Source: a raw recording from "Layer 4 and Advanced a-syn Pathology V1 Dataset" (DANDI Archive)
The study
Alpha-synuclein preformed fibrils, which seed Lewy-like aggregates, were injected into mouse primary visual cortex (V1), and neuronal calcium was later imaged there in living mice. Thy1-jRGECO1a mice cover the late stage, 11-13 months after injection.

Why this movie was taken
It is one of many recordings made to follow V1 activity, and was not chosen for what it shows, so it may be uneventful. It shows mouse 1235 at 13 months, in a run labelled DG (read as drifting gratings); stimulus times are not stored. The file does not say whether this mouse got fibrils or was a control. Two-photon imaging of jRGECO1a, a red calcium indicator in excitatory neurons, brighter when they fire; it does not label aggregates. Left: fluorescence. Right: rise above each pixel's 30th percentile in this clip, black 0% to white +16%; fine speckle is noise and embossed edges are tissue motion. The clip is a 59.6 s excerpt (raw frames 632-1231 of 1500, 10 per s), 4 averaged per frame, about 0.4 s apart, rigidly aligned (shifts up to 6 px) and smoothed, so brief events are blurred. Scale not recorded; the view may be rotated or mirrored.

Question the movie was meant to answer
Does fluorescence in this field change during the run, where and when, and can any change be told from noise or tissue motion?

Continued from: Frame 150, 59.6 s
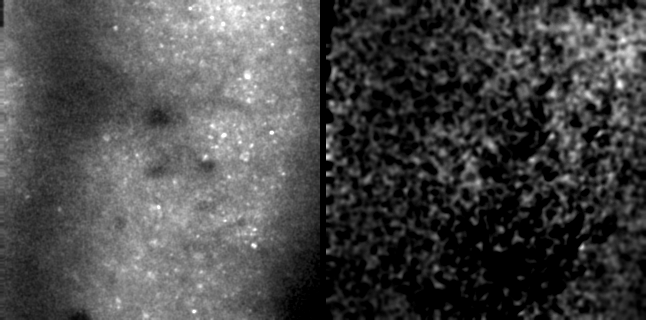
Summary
Thy1-jRGECO1a excitatory neurons report spiking as calcium enters and binds the sensor. In V1, gratings make tuned cell bodies flash and drive reliable neuropil responses [PMC6181368, PMC5519560]. Here no cell body clearly flashed in 59.6 s; only diffuse neuropil and small puncta changed.

From 4.0 s the neuropil on the flank away from the dim band brightened, followed by an arch across the upper field. Arches recurred through the whole clip about every 2.6 s, the flank leading by roughly half a second. They were strongest at 8.8, 11.2, 14.0, 16.8, 19.6, 22.0 and 24.8 s (5-10%), small between 27 and 36 s, moderate at 38.8-39.2, 45.2 and 49.6 s, and strong again at 58.8 s. The broadest rise was at 24.4-25.2 s. During a large brain movement at 56.8 s upper and central puncta lost contrast, and the lower flank then fell about 8% below baseline before recovering. Puncta gained and lost contrast in step with the cycle, so tissue moving through focus probably causes much of it, possibly with population calcium superimposed.

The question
Partly answered. Fluorescence changed beyond speckle noise: coherent neuropil territories brightened and dimmed over about a second, as in the arch at 14.0 s and the flank at 24.4 s, against the nearly flat field at 35.2 s. Changes were mainly in the flank and upper neuropil, less often central or lower.

The main rhythm looks more like motion than activity. In its territories punctum contrast changed two to four times as much, proportionally, as the neuropil; in five other recordings of the dataset the typical ratio was only 0.5-0.9. Lysosomal jRGECO1a puncta should respond less than their surroundings to calcium, not more [PMC4846379]. Sideways displacement followed the rhythm only weakly, so depth or tilt is likelier.

A visual response is possible but small. Four other grating runs of the dataset carry a clear 4.0 s repeat that a spontaneous run lacks, so 4.0 s is probably the stimulus cycle. The 2.6 s rhythm does not match it, but whole-field fluorescence here also has a weak 4.0 s component, about 0.5% in amplitude, at a roughly similar point in the recording cycle. Without stimulus times this is tentative, and nothing here bears on pathology.

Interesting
1. The neuropil cycle repeats about every 2.6 s, usually flank first, with intervals of 1.6-3.2 s. The recurrence is secure and a focus change is its likeliest cause; what moves the tissue is not known. Slow body movement, or aliased breathing or heartbeat, could set it. Analyse unaveraged frames alongside breathing and locomotion records, and image a calcium-insensitive fluorophore simultaneously.

2. No cell-sized rise above 8% was found here, nor in another grating run from this mouse at 13 months, whereas the same search found dozens of sites in this mouse at 12 months. A different field or depth, a clouding window, or changed activity could explain this; one animal cannot say which. A z-stack and matched fields would help. The fixed bright puncta could be lysosomal sensor, lipofuscin or boutons; LAMP1 staining and spectral imaging would distinguish these.

3. The weak 4.0 s component may be a grating response buried under motion. My confidence is low: in this clip its punctum-to-neuropil ratio, about 1.3, lies between calcium-like and focus-like values. Stimulus records with three-dimensional motion correction would test it, and pupil and running records would show whether the weaker stretch after 27 s reflects arousal or simply less movement.

